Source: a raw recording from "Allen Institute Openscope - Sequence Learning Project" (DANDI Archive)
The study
Head-fixed mice on a running wheel passively watch three 2 s greyscale natural movie clips (A, B, C) while two-photon microscopy images four visual cortical areas at two depths each. Sessions in random order come before and after training in the fixed order A-B-C. The collection was made to ask whether cortical neurons come to predict a learned sequence, and whether this is common to several areas.

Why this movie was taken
It is one routine excerpt of many, not chosen for its content. It covers A-B-C repeats 292-302 of 500, 29 min into a training session (2 earlier ones on record). Awake male mouse 684475, 107 days old, Cux2-CreERT2;Camk2a-tTA;Ai93: GCaMP6f in upper-layer excitatory neurons, brighter when a cell fires. One plane in lateromedial visual cortex (LM), 270 µm deep. Left: fluorescence, fixed contrast. Right: dF/F against each pixel's median in this clip, black 0% to white +42%; flickering speckle is noise. 142 frames over 59.26 s, about 0.42 s apart, each averaging 4 raw frames, which blurs fast events; smoothed, motion-corrected, cropped. Pixels 1.19 µm. A starts at -1.2 s, B at 0.8, C at 2.8, then each about every 6 s, without gaps. Recorded running speed is 0 throughout.

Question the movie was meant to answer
Which structures in the field change in brightness, when, and is there any consistent relation to clips A, B or C?

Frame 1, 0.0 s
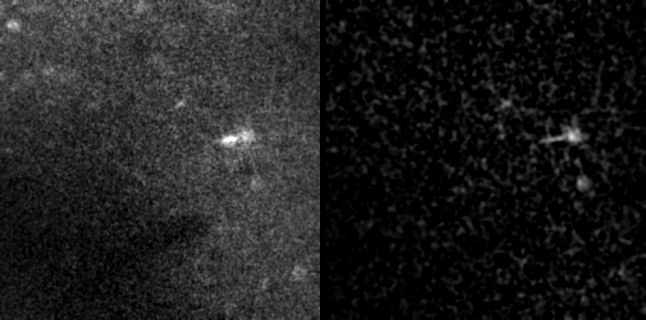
Upper-layer excitatory neurons in the lateromedial visual area (LM) are being filmed in an awake, stationary mouse as a learned-order movie, A-B-C, loops without pause. LM receives much of its drive from primary visual cortex. When one of these neurons fires, calcium enters through voltage-gated channels and binds GCaMP6f, which brightens quickly and then fades over a few hundred milliseconds, so each signal trails and smears the spikes behind it. Excitatory neurons here typically fire sparsely, so few should be lit at once. The test is whether any cell returns at the same point of each 6 s cycle; a clip-locked response alone would not separate visual tuning from learned prediction.

At this moment, 1.2 s into clip A, at least two neighbouring neurons hold calcium above their own medians. In one, the signal fills the cell body; the other is a rounder, weaker soma nearby. A thin band leading from the first could be a dendrite, but it lies across the steadily bright soma next door, which looks flattened here, so a slight tissue or focus shift could also produce it. That bright neighbour shows that high baseline indicator is not the same as activity. Most of the field is quiet, and its dark part is probably shaded by a surface vessel. Because the onset was not filmed, the link to A remains open.

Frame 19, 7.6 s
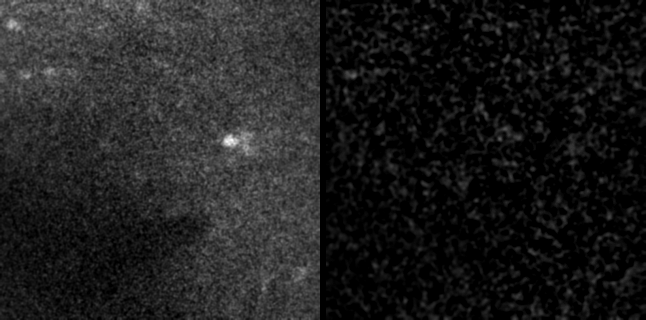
Activity passes from one small group of neurons to another rather than rising across the field. The two cells active in the first A fade within about a second, as expected after a short burst once calcium is pumped out and GCaMP6f unbinds. A third soma of the central cluster, about 14 µm from the first, then fires at 2.1 s, 1.3 s into B. A neuron at the field's edge is faint late in B, fires at 3.4 s, 0.6 s into C, is back at baseline by 4.6 s, and fires again at 5.0 s, just into A. These are two separate bursts, not one lasting signal. Late in C (4.2 s), a soma in the far upper group and one at the vessel shadow's margin fire strongly and then decay, while the third central soma rises again around the switch to A.

At 5.9 s, 1.1 s into the next A, the rounder soma returns weakly, almost at the phase of its first signal. By 6.3 s a distant soma shows a faint ring, consistent with GCaMP excluded from the nucleus. By 7.6 s, in B, nearly all are quiet. One cycle cannot establish clip locking.

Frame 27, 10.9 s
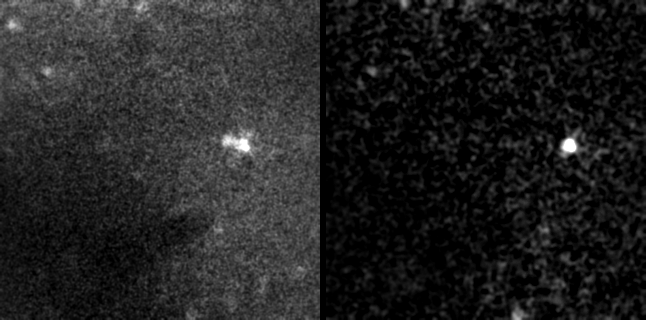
The local population has moved from near silence into a relay of brief bursts, each cell firing at its own moment, so spiking stays sparse even while several cells are recruited. Two neighbouring somata rise faintly in late B (8.0 s). At the B-to-C boundary (8.8 s) one is strong, its partner weak, and the neuron at the field's edge is also bright; it was already firing at 8.4 s, in late B. Both strong signals are falling by 9.2 s, as a neuron beside the vessel shadow's tip starts rising. It peaks at 9.7 s together with a distant soma near the field's corner, its teardrop shape perhaps including a dendrite base, and has lost more than half its signal by 10.5 s.

At 10.9 s, 0.1 s into A, a soma in the central cluster is strongly lit. A faint rise at 10.5 s suggests drive began in late C. The same soma was raised around 5.0 s, at the same phase: a first repeat, although it also fired in B at 2.1 s. The edge neuron is likewise the one seen earlier, but its burst now begins late in B rather than in C, arguing against strict locking.

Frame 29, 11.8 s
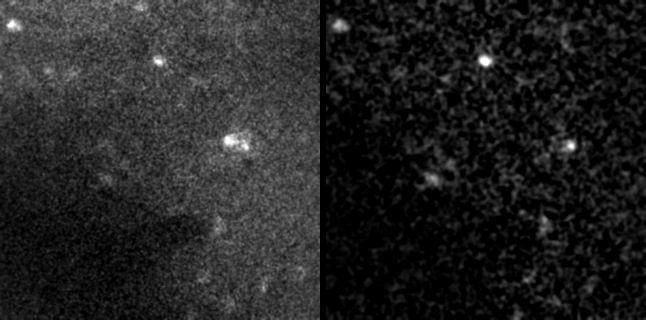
Early clip A recruits a scattered set of neurons almost together, a broader burst than the one-by-one relay before it. By 11.3 s, 0.5 s into A, the corner soma far from the central cluster is strongly lit again: it had fired at 9.7 s, in C, and fallen to near baseline by 10.9 s, so this is a second burst. An upper-field soma is rising, and weaker signals appear at the edge of the vessel shadow and beside its tip. The central soma stays bright at 11.3 s and has clearly faded by 11.8 s, as expected if its firing stopped and calcium was being cleared.

The active cells then diverge: the upper soma keeps brightening, so it probably kept firing, while the corner and shadow-edge cells decline. The central cluster's steadily bright neighbour shows little dF/F, again separating baseline from activity.

Shared onset over distance fits common visual drive from A's opening scenes, but a spontaneous network fluctuation could look the same, and the corner cell's firing in C already argues against a pure A response. The next A, at 16.8 s, will test whether this group returns.

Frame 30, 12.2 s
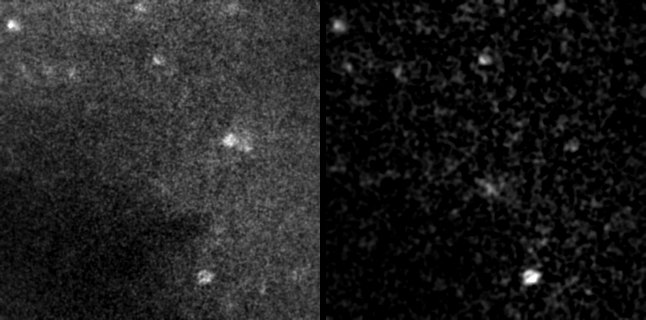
Late in A, the early-clip group fades while a different neuron fires, so activity again moves from cell to cell within one clip. Below the vessel shadow, a soma that was barely above baseline at 11.8 s is the strongest signal by 12.2 s, 1.4 s into A. A jump this large within one averaged frame suggests a short burst of several spikes. Its rim outshines its middle, consistent with GCaMP6f kept out of the nucleus.

Meanwhile the upper soma has dropped to about half, so its firing has probably slowed or stopped. The central soma and the cells beside the shadow sink toward baseline as calcium is cleared, and the corner soma lingers weakly. A faint, irregular patch in mid-field may be a dendrite or an out-of-focus cell, but it is close to noise.

The ring-shaped soma raised at 6.3 s, 1.5 s into the previous A, lay more than 100 µm away, so this is a different cell rather than a repeat. Its own return can be tested near 18.2 s.

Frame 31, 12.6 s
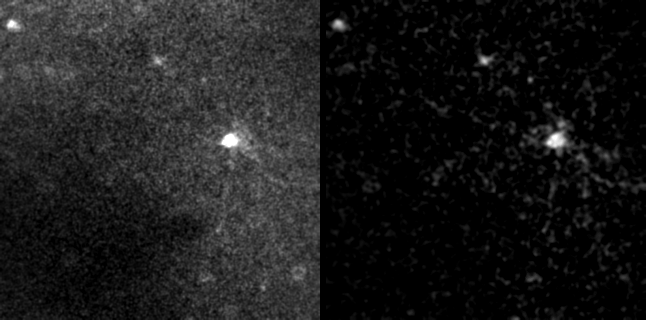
Late in A, 1.8 s into the clip, firing passes to the steadily bright neuron of the central cluster. Near its median at 12.2 s, it is strongly lit one frame later, so it probably fired a burst of several spikes. This cell was a useful example of high baseline without activity; it is now clearly responsive too. Its soma looks filled rather than ringed, perhaps because this bright cell has indicator in its nucleus, though saturation could hide a ring.

Faint thin streaks run outward from it, visible in both fluorescence and dF/F. They are probably its dendrites, where back-propagating spikes can open calcium channels, but other cells' neurites could contribute.

The soma below the vessel shadow falls almost to baseline within one frame, fitting a brief burst followed by rapid clearance. The corner and upper somata hold weak signals, the corner cell probably through continued firing. The mid-field patch has faded. The central neuron's return can be tested near 18.6 s.

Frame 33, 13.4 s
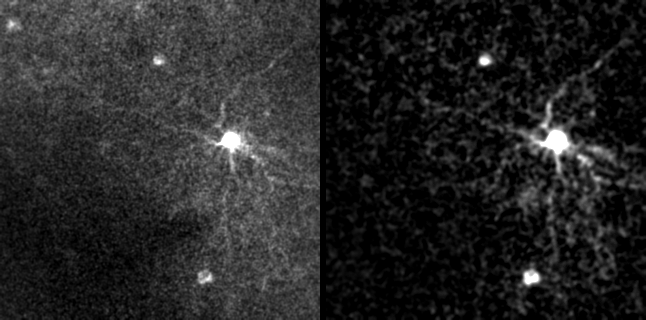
The central neuron's firing intensifies across the switch from A to B, and by 13.4 s, 0.6 s into B, calcium has risen through its dendrites as well as its soma. The soma already reaches display saturation at 13.0 s; one frame later several branches continuous with it stand out over many soma diameters. This strengthens the earlier reading of the faint streaks as its dendrites. Strong repeated spiking probably back-propagated into them and opened calcium channels. Local dendritic spikes could add to this, or a slight focus shift could sharpen the branches.

The soma below the vessel shadow, nearly down at 12.6 s, is strong again at 13.0 s and ring-shaped at 13.4 s, so its brief burst was probably followed by a second. The upper soma also rises again, while the corner cell fades.

Shared B-onset drive may explain these two rebounds, but the central neuron began in late A. The next transition, at 18.8 s, tests both.

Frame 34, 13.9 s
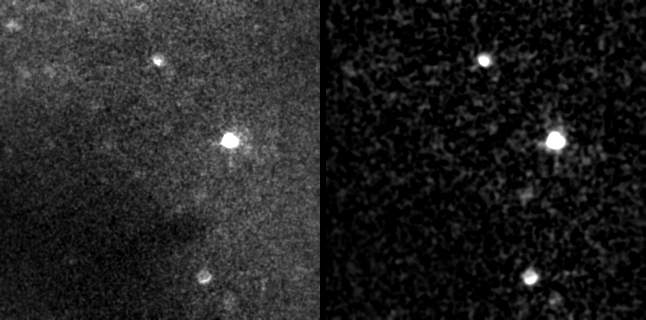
The central neuron's dendrites lose most of their calcium signal within one frame while its soma stays saturated, so by 13.9 s, 1.1 s into B, its most intense firing has probably ended. Only short stubs near the soma remain above noise. Thin dendrites have much more membrane per unit volume than a soma, so pumps and exchangers clear their calcium faster, and their signal was weaker to begin with. The brief dendritic signal points to a short peak of strong spiking, or a local dendritic event, around 13.4 s. Saturation hides whether the soma is already declining or still firing more slowly. A small focus shift could also remove the branches, though the other two active somata keep their shape.

The upper soma stays strong and the ring-shaped soma below the vessel shadow weakens only slightly, so both may still be firing into mid-B. A faint patch beside the latter may be another cell starting, but it is close to noise.

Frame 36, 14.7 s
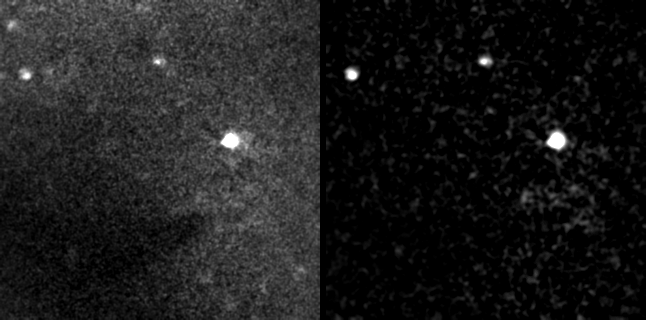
Late B silences one neuron, recruits another far across the field and leaves the central neuron loaded with calcium, so this cell outlasts the brief bursts around it. The late-B recruit was near baseline at 13.9 s, is strong by 14.3 s, 1.5 s into B, and holds at 14.7 s. That sustained signal suggests continued firing rather than a single brief burst. The ring-shaped soma below the vessel shadow fades to a faint ring and then to near baseline, so its second burst has probably ended; the upper soma declines more slowly, perhaps with occasional further spikes.

The central soma remains saturated after its dendrites dimmed, consistent with a large calcium load still clearing, continued firing, or both. A faint diffuse rise between it and the shadow's tip may be neuropil activity or a slight focus shift, but barely exceeds noise.

The recruit is the stronger of the two neighbouring somata that fired from 8.0 to 9.2 s, so it has now returned in late B on the next repeat. The edge neuron that fired with it then stays dark, so the two are not driven together every time. The recruit's next return can be tested near 20.3 s.

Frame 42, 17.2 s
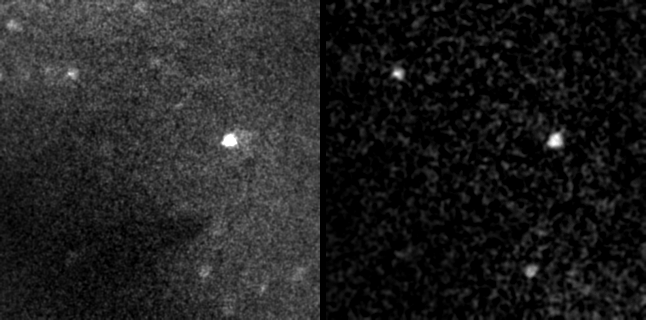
The central neuron fires again as C begins, then falls nearly silent. At 15.1 s, 0.3 s into C, its saturated soma looks larger and its dendrites reappear, as a stub below and a faint streak on the opposite side, so the long signal seen in B was not only old calcium clearing. The dendrites fade within a frame, while the soma shrinks gradually and drops out of full saturation by 17.2 s. This slow decline probably reflects a large calcium load and a heavily bound indicator, perhaps with a few late spikes.

The late-B recruit and the upper soma fade by 16.0 s, leaving mid-to-late C almost empty apart from this cell.

At 17.2 s, 0.4 s into A, two distant somata brighten together, one in the upper field and one below the shadow's tip. Clip A again recruits scattered cells, but the upper soma from the previous A has not returned, so the same group is not clearly repeating. Some cells may respond later.

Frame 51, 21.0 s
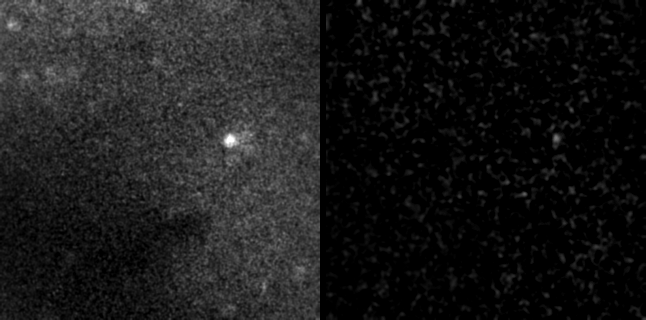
Clip A recruits a brief, scattered burst, then the population quietens through B, while the central neuron finally clears its long calcium load. By 17.7 s, 0.9 s into A, the distant upper soma has brightened further, a second upper soma is strongly lit and the teardrop cell beside the shadow's tip rises weakly. By 18.5 s the first is silent and the second nearly so, fitting short bursts.

The second soma lies about 46 µm from the upper cell of the previous A, which stays near baseline, so A recruits a largely different set this time. The teardrop cell, weakly active in both, is a candidate repeat.

The central neuron has no new large burst or dendritic signal in late A or early B. Its fall to near baseline by 21.0 s has a time constant of about 2.7 s, against 0.4–0.8 s for other cells here, suggesting slow calcium removal or tapering spikes. A faint neighbour persists beside it.

The soma below the shadow is only weak, at 18.1 s in A and again at 20.2 s in B. At 20.6 s, 1.7 s into B, the late-B recruit and the edge neuron rise together, modestly. The recruit has now returned at this phase in three consecutive repeats.

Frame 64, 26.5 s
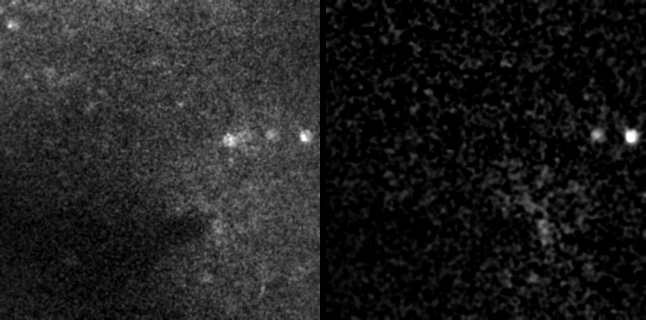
The neuron below the vessel shadow becomes the best candidate so far for a response tied to clip A. Faint at most in mid-C, its soma is saturated by 23.5 s, 0.7 s into A, still saturated at the A-to-B switch, and weak by 25.6 s. Staying high this long suggests repeated spiking; the fluorescence ring fits GCaMP6f kept out of the nucleus. It also fired late in the A at 10.8 s and weakly in the next, though onset and strength vary. A soma beyond it, cut by the field's border, fires with it at 24.4 s.

Other cells fire around it: one beside the shadow in late C (22.7 s), two weak upper somata in A, and in B a faint ring-shaped soma near the shadow's tip and another inside the shadow (26.1 s). By 26.5 s, late in B, the edge neuron is strong, a third rise near this phase after 8.8 and 20.6 s. A weaker neighbour about 41 µm away, dark on both those occasions, joins it, while the far late-B recruit is missing. The shadow-tip signal appears in C, A and B, weakening its link to A. Its diffuse rise at 26.5 s could be neuropil activity or a focus shift.

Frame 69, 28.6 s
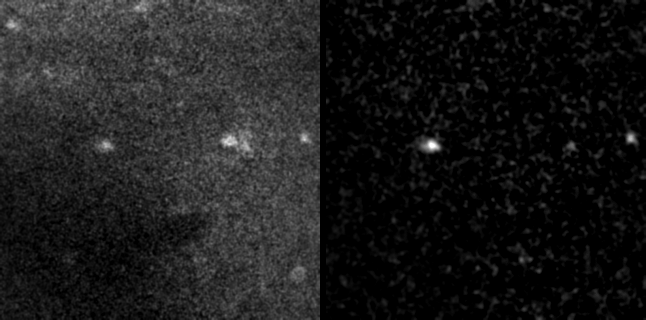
The population quiets as C begins, then two neurons carry late C, and both show hints of a preferred phase. The edge neuron's late-B burst ends quickly: it is faint at 26.9 s and near baseline by 27.3 s, and its partner is gone too. It then fires again, returning 0.8 s into C, peaking at 28.2 s and weakening by 28.6 s. This second rise after a full decay means new spikes, not lingering calcium. Its late-B and C phases match its own bursts at 8.8 s and 3.4 s.

A soma beside the vessel shadow starts at 28.2 s and is strongly lit by 28.6 s, 1.7 s into C. The same cell fired at 22.7 s, 1.8 s into the previous C, so it has repeated late in two consecutive C clips after being silent in the earlier ones. The teardrop cell of 9.7 s, at the shadow's tip, is a different neuron about 165 µm away.

A weak patch at 28.2 s lies between the shadow's tip and the neuron below it, and is probably another cell or neuropil. The diffuse shadow-tip signal vanished within one frame, so it was brief neuropil activity or a focus shift.

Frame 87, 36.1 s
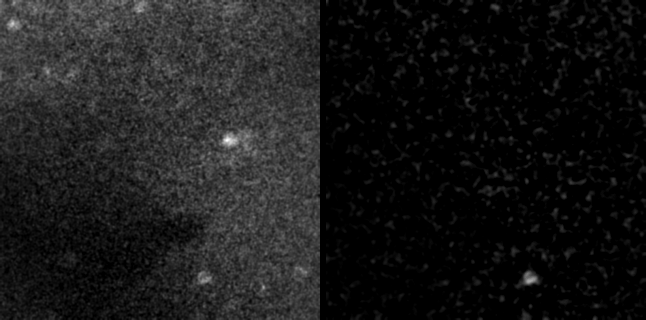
The network stays sparse, with a few small events over more than a full cycle, until a neuron below the vessel shadow's tip fires in mid-A. Across the C-to-A switch (28.6–29.4 s) the central-cluster soma of 10.9 s rises weakly, at the phase it showed around 5.0 and 10.9 s. The cell beside the shadow has faded to a trace by 29.8 s, and the edge neuron is dark, so both late-C bursts ended. A faint soma inside the shadow appears early in B (31.1 s).

At 32.4 s, 1.5 s into B, the edge neuron and its neighbour rise together weakly, as at 26.5 s. This strengthens the pair's late-B preference, while the edge cell's absence at 33.6 s weakens its link to C. A soma cut by the field's corner is also lit. The cell beside the shadow shows no rise in late C, so it probably skipped this repeat.

At 36.1 s, 1.2 s into A, the soma below the shadow is clearly raised, after a faint, slightly offset signal at 35.3 s. It stayed near baseline through the A before, suggesting a variable, cycle-skipping response.

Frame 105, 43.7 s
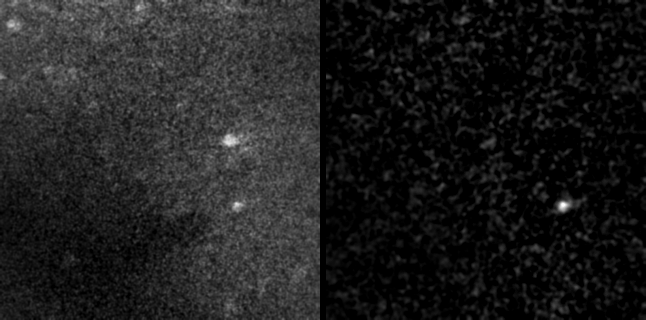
The population relays brief, isolated bursts through late A and B, then goes quiet through C and the next A. As A ends (36.6–37.0 s) the edge neuron's neighbour fires, and at 37.0 s, just into B, a small elongated structure in mid-field is strongly lit, with faint thin processes around it, fading over the next second. Its narrow shape and processes suggest a soma grazed by the plane or a thick dendrite; brain motion is less likely, since the central soma is not similarly stretched. The soma below the shadow's tip, raised in mid-A, is already near baseline.

The edge neuron's neighbour then fires a second burst, peaking at 38.2 s, 1.3 s into B, and still raised at 38.7 s. It has now been active late in B in three consecutive repeats, this time while the edge neuron stays dark.

By 42.4 s, 1.5 s into A, the soma below the shadow shows no clear response, further weakening its link to A. From 42.9 s, at the A-to-B switch, a soma beside the shadow's tip is strongly lit, still so at 43.7 s. It lies about 33 µm from the teardrop cell and was not strongly active before.

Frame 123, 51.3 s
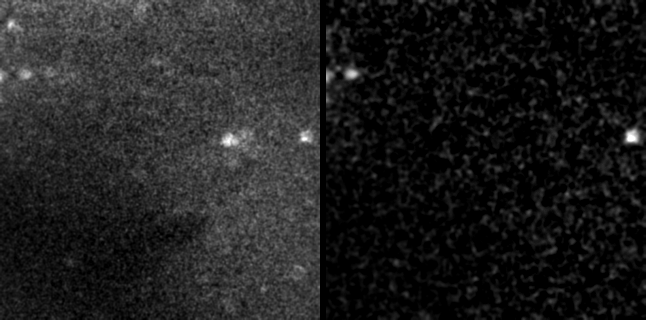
Firing thins out through C and falls nearly silent in the next A, then several neurons fire in turn around the switch from B to C. The soma beside the shadow's tip is back near baseline by 45.0 s, 0.1 s into C, then fires again at 45.4–45.8 s, almost as strongly as before, and fades by 46.2 s. This second burst, and its activity in both B and C, argues against strict tuning to one clip. Late in C (46.7 s) a central-cluster soma and the cell beside the shadow rise weakly, each near a phase it has used before.

A faint ring-shaped soma below the shadow's tip appears at 47.5 s, 0.6 s into A. If it is the earlier A candidate, it has returned at a similar phase, but weakly.

From 50.4 s, 1.5 s into B, the far late-B recruit rises first, with only a faint signal in the edge neuron. A neighbour of the recruit, cut by the field's border, follows at 50.9 s, and by 51.3 s, 0.4 s into C, the edge neuron is strongly lit. The recruit and the edge neuron also fired around this phase at 8.8 and 20.6 s. A shared visual drive fits, though a spontaneous fluctuation cannot be excluded.

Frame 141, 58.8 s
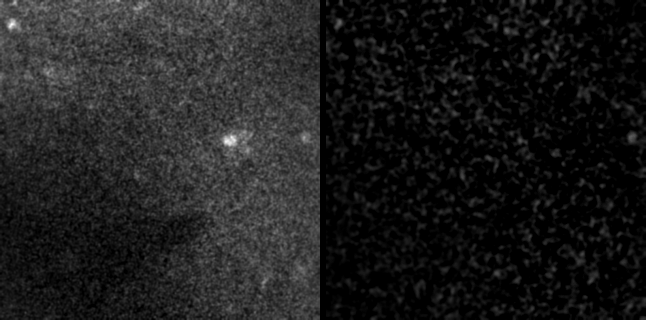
The B-to-C burst ends, firing passes through the central cluster in A, and the edge neuron then fires hard in the next C. The edge neuron peaks at 51.7 s and is almost clear by 52.5 s; its distant partners have lost their strong signals, fitting short bursts. At 53.4 s, 0.5 s into A, the steadily bright central neuron rises modestly. Its neighbour fires strongly at 54.2 s, 1.3 s into A, with the rounder soma weakly raised beside it at 53.8–54.2 s. These are the two cells lit at 0.0 s, 1.2 s into A, so their joint activity has recurred at this phase, but only after long silence. The central neuron and its neighbour flicker on into B and are gone by 57.6 s. With no dendritic signal, the central neuron probably fired only a few spikes.

The edge neuron is weak at 56.7 s, late in B, and strong at 58.0–58.4 s, 1.1–1.5 s into C, leaving a tail at 58.8 s. It has now fired in late B or C in seven of ten repeats, with one burst just after A's onset. Firing is sparse and cells skip repeats, but this is a real phase preference, which cannot by itself separate visual drive from prediction.

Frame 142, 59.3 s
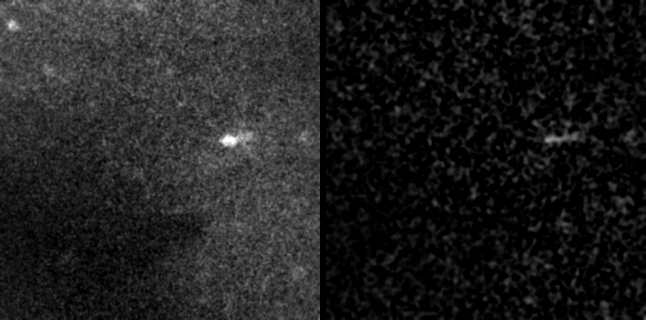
The central cluster may be starting to fire again as clip A begins, while the edge neuron's remaining signal is the tail of its late-C burst as calcium is cleared. By 59.3 s, about 0.4 s into A, a modest dF/F rise spans the steadily bright central neuron and its neighbour as one narrow band, absent a frame earlier. It could be a few spikes in both cells, or calcium in a neurite running between them. However, the band is thinner than a soma and the bright cell itself looks flattened in fluorescence, so a small tissue or focus shift could produce it without spiking. With the recording ending here, neither persistence nor decay can be checked.

If real, this rise comes at nearly the same point of A as the central neuron's weak rise at 53.4 s, and earlier than its strong burst at 12.6 s. It suggests at most a loose A preference and leaves the overall picture unchanged: sparse, variable activity in which some cells favour one part of the sequence but skip many repeats.

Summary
Excitatory upper-layer LM neurons receive visual and local cortical input. Their spikes admit calcium, which brightens GCaMP6f and is then cleared. Activity here was sparse: small, changing groups fired briefly, separated by near silence.

Scattered cells rose together early in A at 11.3 s, then a soma below the vessel shadow fired at 12.2 s. From 12.6 s the steadily bright central neuron fired hard, with signal in its dendrites at 13.4 s and again at 15.1 s. Its soma neared baseline only by 21.0 s.

The soma below the shadow was saturated from 23.5 to 24.8 s and raised at 36.1 s. One edge neuron fired repeatedly, most strongly at 8.8, 26.5, 51.7 and 58.0 s. Activity thinned from 39 to 42 s, and a central-cluster cell fired strongly at 54.2 s. The ending at 59.3 s is ambiguous between weak activity and tissue movement.

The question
The movie shows what changed and when: mainly individual somata, plus one neuron's dendrites. Several cells do have a loose relation to the clips, but they skip repeats.

The edge neuron fired in late B or C in seven of ten repeats (not near 14, 38 or 44 s), with one burst just after A's onset (5.0 s). A far soma was active around late B to early C at 8.8, 14.3, 20.6 and 51.3 s. The edge neuron's neighbour was active late in B at 26.5, 32.4 and 38.2 s. One central-cluster soma rose around the C-to-A switch at 5.0, 10.9, 29.4 and 46.7 s, though also in B. A cell beside the shadow fired late in C at 22.7 and 28.6 s, and weakly at 46.7 s. The best A candidate, below the shadow, was strong at 12.2 and 23.5 s, weaker at 18.1 and 36.1 s, and at most faint in the other As; it also fired in B at 13.4 s. The signals at 17.2 and 35.3 s are slightly displaced, so they may be a neighbour.

Of 33 active structures, 13 aligned to the 6 s cycle better than chance, against 0 to 2 for other repeat intervals. Shared fluctuations can mimic this, so it is support rather than proof. In a primary visual cortex recording from another mouse, 109 of 114 aligned. With about ten cycles in fixed order, visual tuning and prediction cannot be separated.

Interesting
1. The central neuron's calcium stayed high for about 8 s, and its fall had a time constant near 2.7 s against 0.4–0.8 s in other cells. This could mean tapering spikes, or slow clearance in a cell with abundant or nuclear indicator. The long event is clear; its cause is uncertain. Test: unaveraged traces across the session, targeted electrical recording, and a nuclear marker.

2. Phase-preferring cells respond strongly, weakly or not at all to repeats, though the mouse never runs. Arousal, adaptation or local inhibition might gate them. Some skips may only look silent: in this mouse line, single spikes are often undetected (PMC8060029). Confidence is moderate. Test: relate all 500 repeats to pupil size and population activity, and compare with random-order sessions.

3. Thin bands cross the central cluster at 0.0 and 59.3 s, both with a flattened bright soma. Sideways shift of the whole field stayed near or below 0.5 µm, so a focus change or within-frame distortion is more likely than drift; a real dendrite remains possible. Confidence in either is low. Test: raw-frame motion traces and a structural, calcium-independent label.

